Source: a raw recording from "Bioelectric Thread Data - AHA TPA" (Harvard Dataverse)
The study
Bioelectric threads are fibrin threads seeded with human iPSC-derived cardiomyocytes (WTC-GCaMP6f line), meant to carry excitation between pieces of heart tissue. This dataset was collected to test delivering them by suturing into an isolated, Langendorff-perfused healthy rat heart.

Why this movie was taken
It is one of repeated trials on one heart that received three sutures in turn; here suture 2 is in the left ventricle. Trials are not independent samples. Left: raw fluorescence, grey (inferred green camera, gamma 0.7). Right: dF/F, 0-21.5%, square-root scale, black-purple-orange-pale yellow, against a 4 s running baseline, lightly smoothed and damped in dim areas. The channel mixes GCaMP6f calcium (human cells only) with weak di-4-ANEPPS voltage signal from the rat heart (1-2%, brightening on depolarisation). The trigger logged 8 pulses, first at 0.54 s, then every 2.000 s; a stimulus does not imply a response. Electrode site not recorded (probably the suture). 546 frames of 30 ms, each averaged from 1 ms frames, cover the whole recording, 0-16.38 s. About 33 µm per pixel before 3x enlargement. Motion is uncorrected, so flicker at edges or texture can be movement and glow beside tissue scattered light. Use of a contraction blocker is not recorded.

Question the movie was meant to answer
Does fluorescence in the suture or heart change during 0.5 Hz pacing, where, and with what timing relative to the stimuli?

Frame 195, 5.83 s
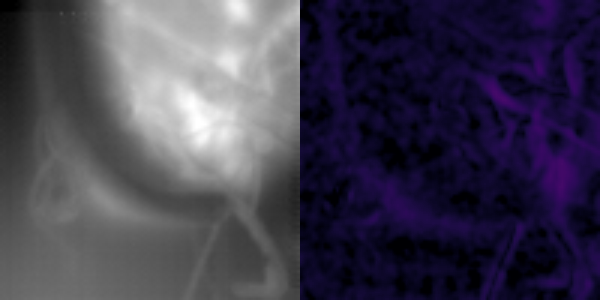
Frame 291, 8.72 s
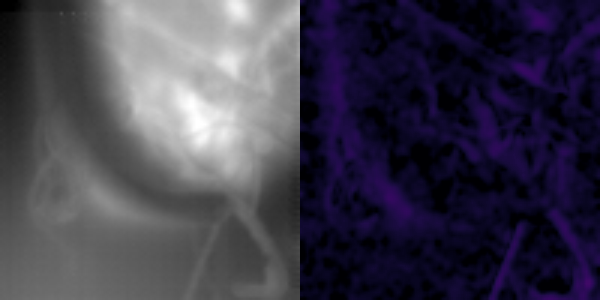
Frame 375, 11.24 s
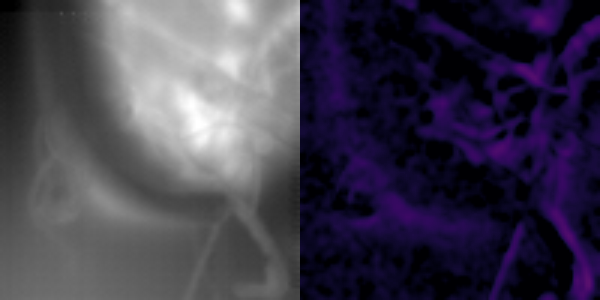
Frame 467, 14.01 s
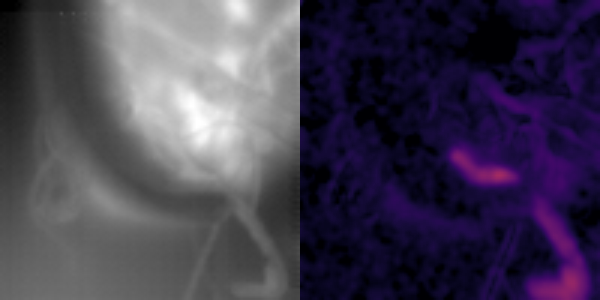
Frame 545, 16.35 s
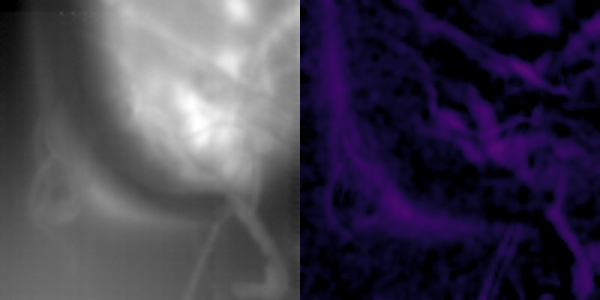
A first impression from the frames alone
One large, graded calcium transient in the human thread, not timed to any pulse. At 13.07 s the thread shows only motion lines. By 13.52 s the bent strand and kinked segment are the brightest structures of the recording, and the raw panel brightens there too. They fade in place by 14.01-14.46 s. This is GCaMP6f calcium in human cardiomyocytes rather than displacement. My notes place the start near the wall exit at about 13.3 s, with spread to the tip and kinked segment within 0.08-0.12 s, about 0.75 s after the 12.54 s pulse. An ordered spread suggests one connected tissue, conducting slowly (about 1-2 cm/s) after a spontaneous or long-delayed start. The spread covers few frames, and only about half the frames are distinct, so the speed is a rough estimate.

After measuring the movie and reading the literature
Sutured human heart thread fires slow calcium waves
A thread of human heart cells stitched into a rat heart occasionally lit up with a slow travelling wave of calcium, and in one of the five events that could be ordered the outer strand lit before the part on the heart wall instead of after it.

The cause was not tested: there is no thread voltage signal, no 1 ms data and no record of the electrode site. What can be seen is this. The human thread fires once in the main recording. Calcium rises first, at 13.29 s, where the strand leaves the ventricular wall, then along the free strand and, separately, in the kinked segment on the wall. Half-rise at the strand tip follows the exit by 84 ms, and at the kinked segment by 103 ms (93-109), well beyond timing noise. The thread does not move. Along the strand this is 1.7 cm/s in projection; tilt would make the true value higher. The first reader's observation stands, with small corrections.

The same thread fires in three of five other movies: eight strand events in four of six movies, all in one heart. Two are unpaced, so pacing is not required. Order between exit and kinked segment can be resolved in five of eight: exit first in one, kinked segment first in four. A fixed optical or timing delay cannot change sign. Yet exit-first rests on one event, and three events cannot be ordered. Moreover, inside the kinked segment the near end leads in both 014 and 017; only the unpaced movie, in which the heart lies differently, has the far end first. So I do not claim a clean reversal along the visible thread. A shifting origin, partly in the hidden stretch, or one hidden origin with variable delays, fits.

'One connected tissue' also needs limits. Within the free strand spread is ordered in the main movie, but in 017 and 016 the foot precedes the bend, probably through scatter or motion. The kinked segment and strand usually fire within 0.2 s, but once the kinked segment fires alone (016) and once the strand fires with no detectable partner (017). Cell loss in suturing, mentioned in the record, could explain a weak link; this is inference.

Timing against pulses is unsettled. Seven of eight pulses here and eight of eight in 015 evoke nothing in the strand. But five of six paced onsets fall 0.7-1.15 s after a pulse (p 0.08; 0.03-0.04 with the isolated event), with dependent events. Spontaneous firing is likeliest, since unpaced spacing is similar; a stimulus influence remains open. Heart-beat phase and the slow wall drop do not explain onset.

Slow, mostly independent firing of acutely implanted human tissue is known (PMC12477673), as are variable graft activation (PMC7523067) and slow conduction in seeded fibrin threads (PMC6004416). What remains new is an ordered wave in an acutely sutured thread whose order varies between events: a new case of familiar behaviour, in one preparation.

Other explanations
1. Long-latency capture, or stimuli biasing the pacemaker: about 0.2. For: six paced onsets fall 0.75, 0.12, 0.85, 1.14, 0.86, 0.74 s after the preceding pulse (R 0.64, Monte Carlo p 0.08; p 0.03-0.04 with the isolated 016 kinked-segment event), and 016 spacing is about 4 s, twice the pacing period. Against: 7 of 8 pulses in 014 and 8 of 8 in 015 evoke nothing in the strand; events within a movie are dependent, so p is overstated (one first event per paced movie: R 0.54, n 3); unpaced spacing is a similar 3.6 s. The 0.12 s event in 017 could be captured.
2. One hidden origin with variable delays to exit and kinked segment: about 0.25, compatible with slow conduction; not separable here.
3. Independent kinked-segment and strand pacemakers with no conduction between them: about 0.1. Each can fire alone, but in the 5 resolvable events they fire within 0.2 s.
4. Heart-beat trigger: below 0.1; beat phases spread (R 0.30, p 0.48, n 8).
5. Trigger by the roughly 8 s drop in wall brightness: about 0.05; coincides with 3 of 8 strand events (016 both, 017 second), but not the others, and such drops in 015 and 012 evoke none.
6. Motion, scatter or display artefact: below 0.02 for the main event.
7. Intracellular calcium wave: below 0.05; speed too high (established knowledge).

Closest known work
Nearest: PMC12477673 (passages opened). Human iPSC mini heart tissues placed acutely in Langendorff rabbit hearts fire slowly (0.34 Hz before implantation, irregular after), with intermittent entrainment to the host. Same: acute graft, slow automaticity, similar rate. Different: no sutured thread; no spatial order in the passages read.
PMC7523067 (passages opened): GCaMP3 human grafts in guinea-pig hearts at 2 weeks, some uncoupled from host and stimulation, slow, with activation patterns varying from beat to beat. Different: cell grafts in scar, not an acute thread.
PMC6004416 (passages opened): cardiomyocyte-seeded fibrin microthreads in culture, 3.7 cm/s at day 7 to 24 cm/s at day 21. Different: not in a heart; faster.
Left as new: the ordered calcium wave along an acutely sutured thread, and its order changing between events, in one preparation.

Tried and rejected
Motion: rejected. Repeated frames near the event: none. Pulse-locked small responses: none. Heart-beat locking: not found. Lock to the slow wall drop: inconsistent. Strict pulse locking: rejected; loose phase bias open. Clean reversal along the visible thread between 014 and 017: not supported, because order inside the kinked segment is the same; narrowed to a sign change in delay. Order in 016 and the first 017 event: unresolved. Shaft order is non-monotonic in 017 and 016 (the foot precedes the bend), probably scatter or motion, but it goes against a simple wave there, so speeds are approximate. Projection: a tilted thread would make true speed higher, not create order. 30 ms averaging and spatial smoothing blur timing, and scatter can mix neighbours, but neither makes 100 ms delays of opposite sign. The 4 s baseline of the dF/F panel was avoided by using raw fluorescence.

